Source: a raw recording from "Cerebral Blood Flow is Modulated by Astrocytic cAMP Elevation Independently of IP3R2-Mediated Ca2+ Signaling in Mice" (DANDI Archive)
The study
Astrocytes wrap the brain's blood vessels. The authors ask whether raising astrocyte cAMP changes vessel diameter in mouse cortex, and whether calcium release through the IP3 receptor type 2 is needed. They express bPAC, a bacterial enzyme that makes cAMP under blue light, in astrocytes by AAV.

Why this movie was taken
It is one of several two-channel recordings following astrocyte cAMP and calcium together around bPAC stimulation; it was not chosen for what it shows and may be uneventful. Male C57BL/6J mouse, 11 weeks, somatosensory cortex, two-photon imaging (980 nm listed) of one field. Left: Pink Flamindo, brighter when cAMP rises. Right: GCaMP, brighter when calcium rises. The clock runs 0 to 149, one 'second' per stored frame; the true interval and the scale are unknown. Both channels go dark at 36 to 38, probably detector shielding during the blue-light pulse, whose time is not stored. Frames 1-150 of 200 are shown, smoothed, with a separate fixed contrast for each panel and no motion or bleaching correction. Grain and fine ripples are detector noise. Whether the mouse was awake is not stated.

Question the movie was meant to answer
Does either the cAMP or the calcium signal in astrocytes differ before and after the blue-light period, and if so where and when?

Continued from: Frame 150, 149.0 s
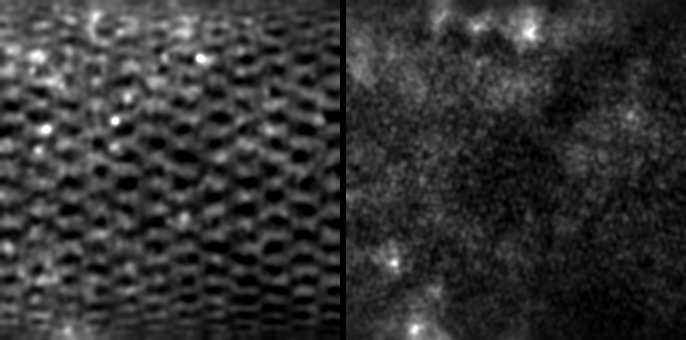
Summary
Astrocytes balance cAMP synthesis against phosphodiesterase breakdown and release much of their somatic calcium through IP3R2. Under blue light, bPAC should make cAMP directly, and the two sensors test whether calcium follows. From 0 to 35 s the cells held a steady baseline. At 36 to 37 s detection was lost, so the onset of any response is hidden.

At 38 s GCaMP stood about 2.4 times its earlier level, raised everywhere and most in the upper cluster, the upper lower-left body and the right-hand territory. It fell to about a third of that rise by 40 s and to 7% by 42 s, territory by territory and in place, then showed a weak second lift of 8 to 12% from 45 to 51 s. The field moved by no more than a pixel, so a focus shift does not explain it. Pink Flamindo rose by about a third in the same pattern, mostly bleed-through, and then kept a faint excess of roughly 5% until about 51 s.

From the mid-60s to 149 s neither signal showed a lasting rise. Changes in small spots and puncta were independent frame-to-frame flicker.

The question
Yes for calcium, weakly for cAMP. GCaMP is raised across the whole field when it reappears at 38 s and is nearly back by 42 s. The same rise appears after the dark period in four companion recordings; in a second recording of this field it lights the same structures (map correlation 0.90), and in all four it climbs further after detection returns, which argues against a detector rebound or simple light effect on the sensor.

Pink Flamindo at 38 to 39 s follows GCaMP at a fixed ratio of one sixth, so it cannot be read as cAMP. The slower excess at 40 to 51 s is more than bleed-through explains, is strongest where the sensor is abundant, and has a counterpart in three of the four companions. It may be a small cAMP rise. In the fourth, an unexplained Pink Flamindo step before the dark prevents comparison. With the pulse time unstored and no control without bPAC, neither change can be assigned to bPAC.

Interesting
1. Separate astrocyte territories raised calcium together, with no wave between them. bPAC-made cAMP could drive this, but so could arousal: an air puff raises astrocyte calcium without detectable cAMP (PMC6981284), and light in the cortex can activate visual pathways without any opsin (PMC11543908). Confidence is high that GCaMP rose and low for the cause. Test light without bPAC, IP3R2 knockout, adrenergic block and locomotion tracking.

2. Pink Flamindo's faint excess outlasted the main calcium rise. cAMP made by bPAC in neurons halves in about 10 s after a short flash (PMC8522238), but the frame interval here is unknown. Pink Flamindo is built on mApple, and the mApple-based R-GECO1 brightens after blue light for about a second (PMC3586699), although Pink Flamindo alone changed little under blue light in HeLa cells (PMC5544736). Confidence is moderate that the excess is real and low that it is cAMP. Test a cAMP-insensitive Pink Flamindo under the same light.

3. Compact spots at lower left and in the upper cluster persist in both channels, mostly at the same one-sixth ratio. Bleed-through of GCaMP is the simplest reading; autofluorescent granules remain possible. Confidence is moderate that they are not cAMP events. Test with each sensor alone and in uninjected mice.

